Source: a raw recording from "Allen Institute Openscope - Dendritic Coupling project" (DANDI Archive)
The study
Awake, head-fixed mice, free to run on a wheel, watch Gabor-patch sequences or natural movies they were habituated to, whose patterns are violated in later sessions. The collection was made to ask whether coupling between apical dendrites and cell bodies depends on how well visual input matches predictions.

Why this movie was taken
It samples a session with violations. Female mouse 662470 (Rbp4-Cre;Camk2a-tTA;Ai93, 98 days old), anteromedial visual area; GCaMP6f in layer 5 pyramidal neurons, brighter when calcium rises with activity. Two planes were recorded simultaneously by two-photon at 9.5 Hz: left, nominal 15 um, aimed at apical dendrites; right, nominal 335 um, aimed at cell bodies. Bright cells can ghost at the same spot in the other panel. Gabor sequences ('fixed' block: four 0.3 s images, 0.3 s blank, every 1.5 s) run throughout; surprise sequences at 7.8-13.5, 27.3-30.0 and 49.9-50.2 s. Mean running speed is listed as 0 throughout. The clip lasts 50.18 s (160 frames, each averaging 3 raw frames, which blurs fast events); motion-corrected, denoised, fixed contrast set separately per panel, gamma 0.7. Scale not recorded.

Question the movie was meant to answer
Does activity in the dendritic and somatic planes change over time, is it related between planes, and does it differ between regular and surprise sequences?

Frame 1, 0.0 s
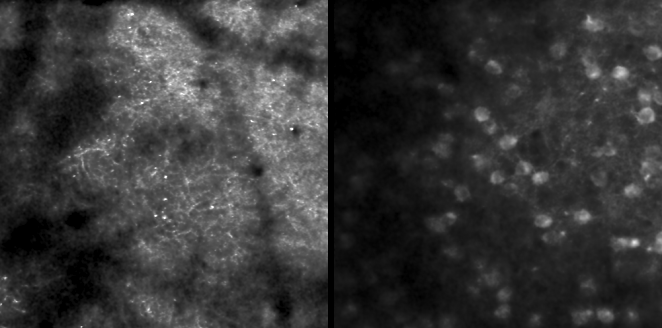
Layer 5 pyramidal neurons of the anteromedial visual area are seen here at two levels: their apical tufts, spread just under the pia, and cell bodies about 320 µm deeper. In other work, basal and perisomatic inputs to these cells carry much of the feedforward drive, whereas tufts receive feedback from higher areas. Strong tuft input can trigger dendritic calcium spikes that promote bursting, and somatic spikes can propagate back into the tuft. The experiment asks whether that coupling changes when a learned Gabor sequence is violated.

The mouse is stationary and the sequence is still regular. In the superficial plane, fine tuft branches interweave into a dense felt, with one branching dendrite and scattered puncta standing out; the dark bands and round gaps are probably blood vessels. In the deep plane, several somata are rings around dim nuclei, as expected when cytosolic GCaMP6f is largely excluded from the nucleus. A handful are brighter and more filled, which could mean recent spiking or simply more indicator; one frame cannot separate these. The sparse cells on one side may reflect vessel shadowing or uneven expression. No population-wide activation is evident, and which tuft belongs to which soma cannot be traced.

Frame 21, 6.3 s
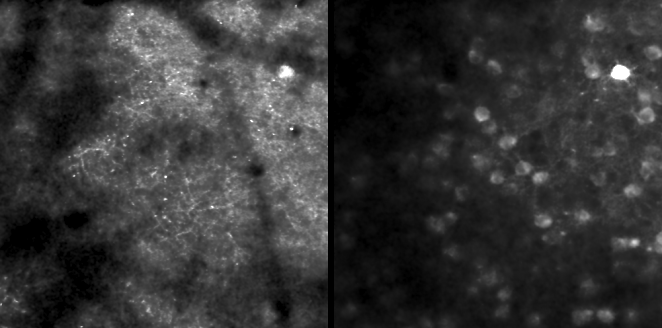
Layer 5 neurons fire mostly one or two at a time, after one brief group event, and all of this happens during regular sequences, before the first surprise. At 0.3 s, close to a sequence onset, at least six scattered somata brighten together, one at the field's edge most strongly, and they recover in about a second. Shared input or chance could explain this; the next onsets recruit no such group. Two edge somata then flare singly, at 1.6 and 2.5 s, another soma brightens at 4.1 s, and one peaks at 5.7 s as a further cell begins its rise. That cell saturates from 6.0 s, and at 6.3 s its proximal dendrites stand out. A rise this large probably reflects a burst of spikes, with calcium entering both soma and nearby dendrites; the roughly one-second falls of the earlier cells fit calcium clearance and GCaMP6f decay.

The soma-shaped spot now in the superficial plane sits exactly opposite this last cell, so it is a ghost, not tuft activity. The tufts show no matching widespread rise. Firing, even in a small group, therefore occurs without violation, and any surprise effect must exceed this background.

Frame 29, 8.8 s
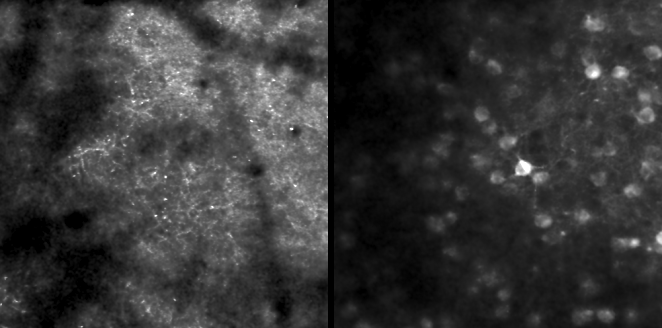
Layer 5 neurons keep firing one or two at a time, and the relay carries from the regular into the surprise sequences without a jump in activity. By 6.9 s the neighbour of the third cell saturates too, and by 7.3 s dendrites radiate from its soma while the first of the pair fades. Those dendrites dim by 7.6 s while the soma stays bright, probably because thin processes clear calcium faster. The soma-shaped spot in the superficial plane shifts with this handover, confirming that it is a ghost. A soma at the field's edge also saturates at 7.3 s, before the surprise.

A soma near the top edge brightens at 7.9 s, and a more central one lights up with its dendrites by 8.5 s, inside the first surprise sequence. In the closely related earlier design only the fourth image is replaced [PMC10860604]; here that would be at about 8.7 s, so this rise may precede the violation itself.

A short tuft branch also brightens at 8.5 s. No bright soma lies opposite, so it is probably real dendritic calcium, but the shared timing does not show that it belongs to the central cell.

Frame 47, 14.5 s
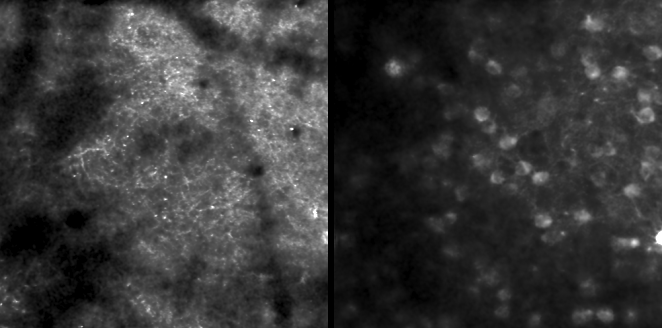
The central layer 5 neuron fires at least twice during the surprise sequences, then falls silent before they end. It is bright with its dendrites at 8.8 s, largely recovered by 9.8 s, bright again at 10.7 s and near rest by 12.6 s. Two spike bursts, one in each of the first two surprise sequences, would fit, but no comparable response is seen in the next two. That could reflect adaptation, unreliable tuning or coincidence. Other cells join in singly: the edge soma that saturated before the surprise flares again at 9.2 s, and a ring-like soma brightens at 11.0 s. A short process in the deep plane flares at 9.8 s without a lit soma, as it did at 5.4 s, so it is probably a neurite of a neuron outside the plane.

Once regular sequences resume, the same edge soma saturates at 14.5 s, so it fires in both contexts, and another soma appears in the dark, sparse region. That region therefore contains expressing neurons nearly invisible at rest. The edge cell ghosts into the superficial plane; a bright patch beside that ghost stayed dark when the same soma saturated at 7.3 and 9.2 s, so real tuft calcium is likelier than a ghost of its dendrite. No tuft-wide rise accompanies either phase.

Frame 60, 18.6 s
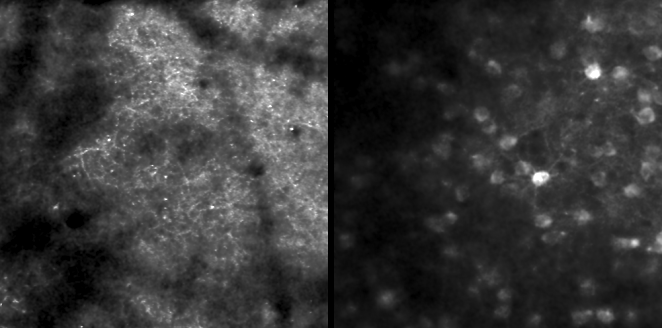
Long stretches of apical tuft now take in calcium one after another, far more extensively than anything seen so far. An upper winding branch lights up at 16.1-16.4 s and is dim by 16.7 s, just as branches farther along the same course, already rising at 16.4 s, reach their peak; all are dim again by 17.4 s. The sequence could be activity spreading through one tuft or two neurons firing in turn. No bright soma or dendrite lies opposite, so this is real tuft calcium rather than a ghost.

The deep plane is not silent: a ring-like soma more than doubles in brightness between 15.8 and 16.7 s, together with the later branches. It could own them, but it also flared at 11.0 s without them, and a soma outside the field is just as possible. In primary visual cortex, tuft transients almost always accompany somatic ones [PMC6974354], so a truly isolated tuft spike is the less likely reading.

Another soma and a deep neurite rise at 17.4 s. Then, by 18.6 s, two widely separated somata flare: the immediate neighbour of the central neuron that fired in the surprise, with its dendrites, and one of the upper pair. A dim third rises in the sparse region while a short piece of tuft far from it lights up with the same time course. All of it happens during regular sequences, so neither tuft events nor coincident firing requires a violation.

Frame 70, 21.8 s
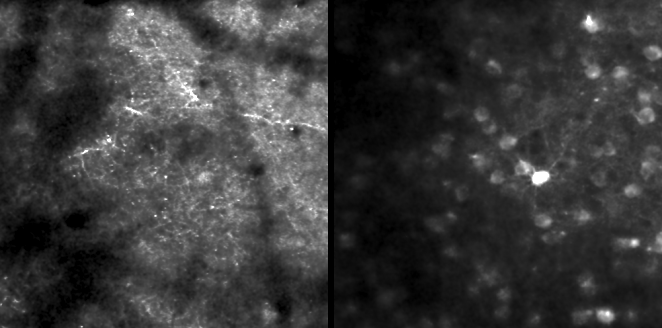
Extensive tuft activity and strong somatic firing occur together here. Several long tuft branches begin to fill across the superficial plane at 21.5 s and peak at 21.8 s. Below them a pyramid-shaped soma near the top edge peaks at 21.5 s, and at 21.8 s the neighbour of the central neuron saturates with its dendrites while the central neuron itself rises more modestly. No bright dendrites lie opposite these branches, so they are not ghosts; a faint patch opposite the saturated soma is one. The aligned segments could belong to one tuft weaving through the plane, or to several neurons.

Three active somata leave the owner open. A burst propagating back into a tuft would fit, as would a dendritic spike driving the burst, or unrelated cells sharing input. Against a fixed pairing, the saturated soma was also bright at 18.6 s with no such tuft signal. The short branch that lit with the central neuron at 8.5 s brightens weakly again as that neuron does.

Before that, the 18.6 s pair decays and firing passes on: the cell beside the upper soma and the pyramid-shaped soma both brighten at 19.6 s, and two edge cells peak around 20.8 s. The sequences are still regular, so even joint tuft and somatic activity needs no violation.

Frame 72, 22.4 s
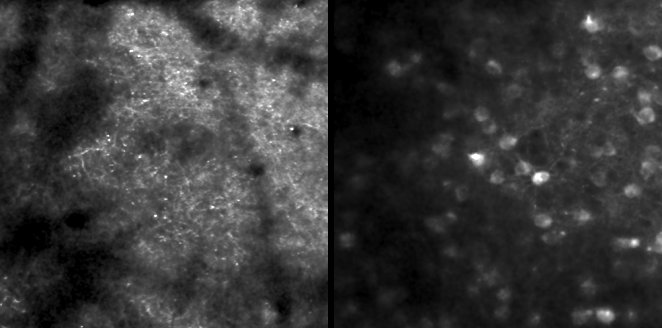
The joint tuft and somatic event ends quickly, with calcium leaving the apical branches before the saturated layer 5 soma beside the central neuron. Most of the long tuft segments have dimmed by 22.1 s and are nearly lost in the felt by 22.4 s, while the soma is still bright but has left saturation. In primary visual cortex, calcium signals also rise and decay more slowly in the soma than in the dendrite [PMC6974354], probably because thin dendrites have more membrane per volume. So this order of decay does not reveal which compartment fired first. One branching tuft segment remains faintly visible, perhaps from slower decay, separate activity or resting indicator.

Firing then passes to other cells. A soma nearby brightens sharply between 22.1 and 22.4 s, most strongly at one corner, possibly the base of a dendrite or an overlapping process, and two cells in the sparse region rise modestly. In the superficial plane a small spot opposite the brightest of these is probably its ghost. A few puncta elsewhere also brighten without a soma opposite, probably small bits of dendrite, but no extended tuft event accompanies these rises. The sequences remain regular.

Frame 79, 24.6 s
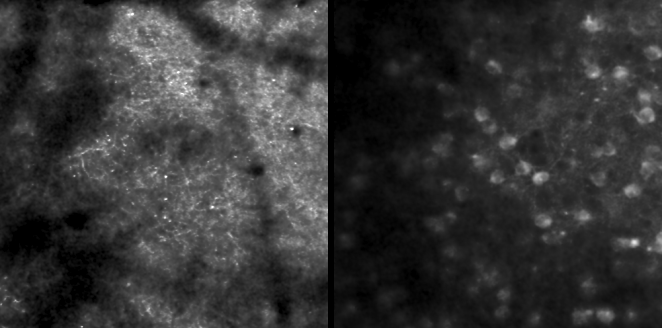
Layer 5 firing subsides here to near rest, even though at least one full regular sequence plays, so the expected images alone do not reliably drive these cells. The central soma and the pair in the sparse region fade without firing visibly again. The only clear new rise is modest: one soma brightens at 24.0 s and is already falling by 24.3 s, probably after few spikes.

In the cell that flared at 22.4 s, the body dims by 23.0 s, while its bright corner stays distinct and leaves a faint spot at 24.6 s. This persistence suggests a thick dendrite base or an overlapping process, although the corner also started brighter. The small spot opposite it in the superficial plane disappears too, supporting a ghost.

The branching tuft segment keeps nearly the same brightness for two seconds. As it also stood out in the first frame, resting indicator now explains it better than slow decay. No new tuft-wide event appears, leaving a quiet baseline before the next surprise.

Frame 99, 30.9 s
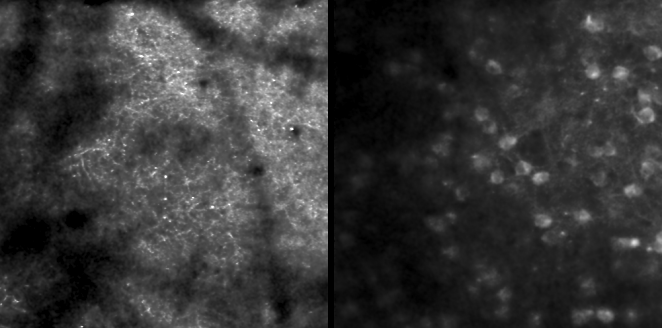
The second surprise period, two sequences long, draws little visible response from layer 5, so violation alone does not reliably recruit these cells. The strongest somatic event begins before it: one of the upper pair is already bright at 27.1 s, saturates at 27.5 s, is much dimmer by 28.7 s and is near rest at 30.0 s, as expected after a brief spike burst. Two cells in the sparse region and one in the central cluster peak more modestly with it at 27.5 s, and a soma at the top edge rose slightly at 26.8 s. If only the fourth image is replaced, the violation comes near 28.2 s, after all of these rises.

One short stretch of tuft does flare at 28.1-28.4 s, about when the replaced image would appear, with no bright soma opposite. The same stretch lit at 14.8 s in a regular sequence, so it is not specific to surprise, and it does not repeat at the second expected violation. A few other puncta brighten from 29.4 s and are fading by 30.9 s as regular sequences resume.

The strong, dendrite-filling flares of the central neuron do not recur here, which weakens the idea that it signals surprise, although brief events could be missed. No extended tuft event is seen.

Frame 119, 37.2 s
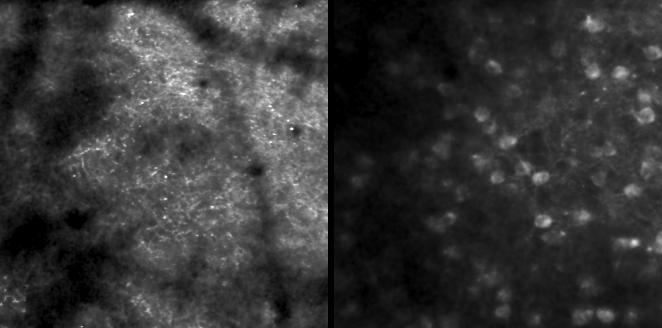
Layer 5 returns to its sparse relay after the second surprise, and the sequences stay regular while tuft and soma join twice. At 32.8 s a soma at the top edge saturates just as a cluster of tuft branches near the top of the superficial plane, plus a patch toward one side, brightens. No soma lies opposite them, and most of this tuft calcium is gone by 33.1 s. The soma fades only over the next four seconds, longer than the roughly one-second falls seen earlier, so further spiking probably prolonged it. It may own some of these branches, but it peaked at 21.5 s with different branches lit.

A nearby soma saturates at 33.8 s and is much dimmer by 34.7 s, closer to a single short burst. A normally near-invisible cell in the sparse region lights up at 35.0 s. A lower soma then saturates at 35.7 s, casting a ghost into the superficial plane, and a cell beside it peaks at 36.0 s. The central cluster stays near rest.

Along with the lower soma, part of the standing-out branching dendrite brightens at 35.3-35.7 s, far from the ghost and so real. A short tuft segment beside the ghost follows at 36.0-36.6 s, probably also dendritic calcium. Shared timing in single events cannot establish shared identity. The 33.8 s burst has no extended tuft partner, so coupling is seen for some bursts and not others.

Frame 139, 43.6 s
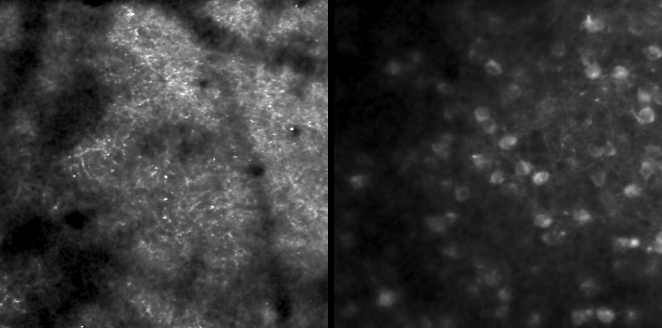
Layer 5 keeps up its sparse firing through regular sequences, and activity shifts from the dense cluster to the sparse region. Just after the last note, at 37.6-37.9 s, several thin tuft branches brighten in two places along the bottom of the superficial plane while a soma cut by the bottom edge rises below. They are not opposite that soma, so they are probably real dendritic calcium; it also brightened at 8.5 s without them, so the pairing is unproven.

One soma brightens at 38.2 s and is back near rest by 39.4 s. The central neuron's neighbour, the cell that saturated at 18.6 and 21.8 s, saturates again at 40.1 s and is much dimmer by 41.3 s, as a brief spike burst would produce. Its dendrites show less than at 21.8 s, and the superficial plane adds only its soma-shaped ghost and a few puncta, so for the second time in three bursts this cell fires without the long tuft branches of 21.8 s.

Two cells in the sparse region light up together at 42.3 s, as they did at 27.5 s; one is fading at 43.6 s as a third appears far from both. Shared input could explain the repeated timing of that pair, though two coincidences are few. All of this occurs without a violation.

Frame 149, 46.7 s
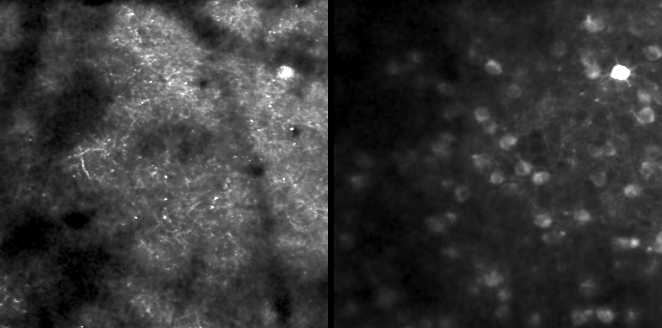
Tuft and soma become active together again, this time more locally. By 45.1 s a long, thin stretch of apical tuft fills with calcium just as a single layer 5 soma saturates. The branch passes over that soma but runs well beyond it, with no matching dendrite in the deep plane, so most of it is not a ghost. This position would suit an apical dendrite rising nearly straight from its cell, but the link remains a guess. The branch is lost in the felt by 45.8 s while the soma fades more slowly, repeating the earlier decay order, which again does not show which compartment led.

Before this, a more telling pairing repeats. A sparse-region soma peaks at 44.2 s together with a short tuft segment well away from it and a thin branch nearer by. The same soma and the same short segment also rose together at 18.6-18.9 s, and the segment is clearly lit at no other time so far. A ghost would lie exactly opposite, so the segment probably belongs to that neuron or shares its input. A bottom-edge soma also peaks at 44.2 s, and another short tuft stretch at 44.5 s.

Afterwards a ring-like soma brightens at 46.1 s, then a nearby cell saturates from 46.4 s with dendrites visible. It produces a soma-shaped ghost, and the only other tuft change is a brief rise in part of the standing-out dendrite far away. The sequences are still regular, so close tuft-soma timing again needs no surprise.

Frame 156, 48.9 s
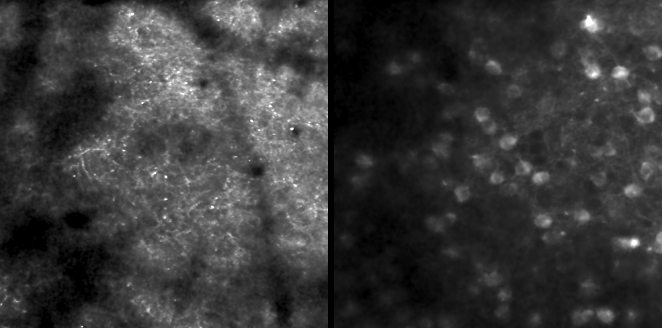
Layer 5 calcium clears from the last burst, and other neurons then become active about a second before the third surprise. The soma that saturated at 46.7 s stays saturated at 47.0 s, begins to fall at 47.3 s and has lost more than half of its visible rise by 48.6 s, with its dim nucleus discernible again, though it is still above its resting level. Its counterpart in the superficial plane fades in step, supporting the ghost reading. A sparse-region cell lights modestly at 48.3 s and is already fading at 48.6 s.

By 48.9 s a pointed soma near the top edge saturates, probably after a spike burst, with a thin process now visible. A soma below it and one bordering the sparse region rise more weakly. Shared input or chance could explain this timing, but not the violation, which has not begun; their decaying calcium could still spill into the surprise.

The tufts show no extended event; a few puncta lit at 46.7 s simply dim. The pointed soma fired together with tuft branches at 32.8 s and does so without them now, so the same cell's bursts can differ in visible tuft involvement.

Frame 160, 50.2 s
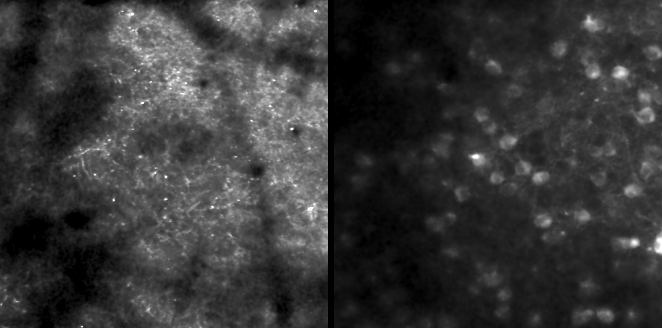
Two layer 5 neurons become strongly active as the third surprise sequence starts, but probably before anything unexpected appears. By 50.2 s an edge soma brightens sharply, along with the bright corner of a cell in the central cluster, the same place that flared at 22.4 s; both were near rest at 49.9 s. If only the fourth image is replaced, the violation would come near 50.8 s, after the clip ends. A response to the first image or chance firing fits better, and this edge soma also fired in regular sequences at 7.3 and 14.5 s.

Before this, the relay continues: the cell bordering the sparse region peaks at 49.2 s, a ring-like soma at 49.9 s, and the pointed soma loses calcium throughout.

A compact patch of tuft, already faintly brighter at 49.9 s, stands out at 50.2 s. It lies near the edge soma's counterpart but not opposite. A patch in this place was dark when the soma saturated at 7.3 and 9.2 s and bright at 32.8 s when it was near rest, so it is tuft calcium with no fixed tie to that cell.

Across the movie, tuft and somatic activity sometimes coincide and often do not, with no consistent surprise effect in these few trials.

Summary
Layer 5 pyramidal neurons combine input near the soma with input to apical tufts beneath the pia, and GCaMP6f reports calcium in both compartments. Here the somata fire sparsely, in an irregular relay that is under way from 0.3 s, when several brighten together: individual cells brighten sharply, probably after spike bursts, and most recover within one to two seconds. Two adjacent central neurons behave differently. One flares strongly only at 8.5-8.8 and 10.7 s, in the first surprise period, with a weaker rise at 21.8 s in a regular sequence. Its neighbour flares at 18.6, 21.8 and 40.1 s, always in regular sequences. Firing nearly subsides at 24.6 s, then resumes, partly with cells that fired earlier.

Extended tuft events are rarer. The clearest come at 16.1-16.7, 21.5-21.8, 32.8, 37.6-37.9 and 45.1 s, each with at least one soma brightening at about the same time, and the tuft signal usually goes first, probably because thin branches clear calcium faster. Many strong somatic bursts, such as those at 33.8 and 40.1 s, have no extended tuft partner. In primary visual cortex about 40% of somatic transients likewise fail to reach the distal tuft, while tuft events without somatic ones are very rare [PMC6974354]. The mouse is listed as stationary throughout, so running does not explain these changes.

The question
The movie answers partly. Activity clearly changes over time in both planes (6.3, 16.7, 21.8 and 45.1 s). The planes are related but not one to one: extended tuft events coincide with some somatic rise, while many somatic bursts lack a tuft event. Most pairings do not repeat; the exception is a sparse-region soma and one tuft segment that rise together at 18.6-18.9 and 44.2 s. No branch can be traced to its soma, and ghosts mimic coupling, so coupling within a cell is not measured. No consistent surprise effect is visible: detected somatic events come at about 2.1 per second in surprise and 2.4 in regular sequences, a difference within chance, and another violation session of this mouse also shows no clear difference. One central neuron is active in the first surprise period but not in the second (27.3-30.0 s), and the third is cut off almost at its start. All the extended tuft events fall in regular sequences, which occupy most of the clip; only short branches light in the surprises (8.5 and 28.4 s).

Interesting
1. A sparse-region soma, nearly invisible at rest, and a short tuft segment well away from it rise together twice (18.6-18.9 and 43.6-44.5 s), and the segment is clearly lit at no other time. They could be one neuron, or two sharing input. Confidence in the timing is high, in shared identity moderate, since two events are few. A longer recording and a depth stack tracing the apical trunk would test it.

2. A compact tuft patch beside an edge soma's counterpart is bright at 14.5 and 50.2 s, when that soma is active, but dark at 7.3 and 9.2 s when it saturates, and bright at 32.8 s when it is near rest. The lit pieces differ somewhat each time. A fixed ghost is therefore unlikely; neighbouring branches of several tufts, or one variably recruited tuft, fit better. Branch-by-branch traces at a faster rate would separate these.

3. One central-cluster cell flares most strongly at one corner at 22.4 s and again at 50.2 s, and a faint spot remains there at 24.6 s. This could be calcium in a dendrite base or an overlapping process. The repeat is fairly certain, the cause is not. A fine depth stack and faster imaging would show whether corner and soma are continuous and which rises first.

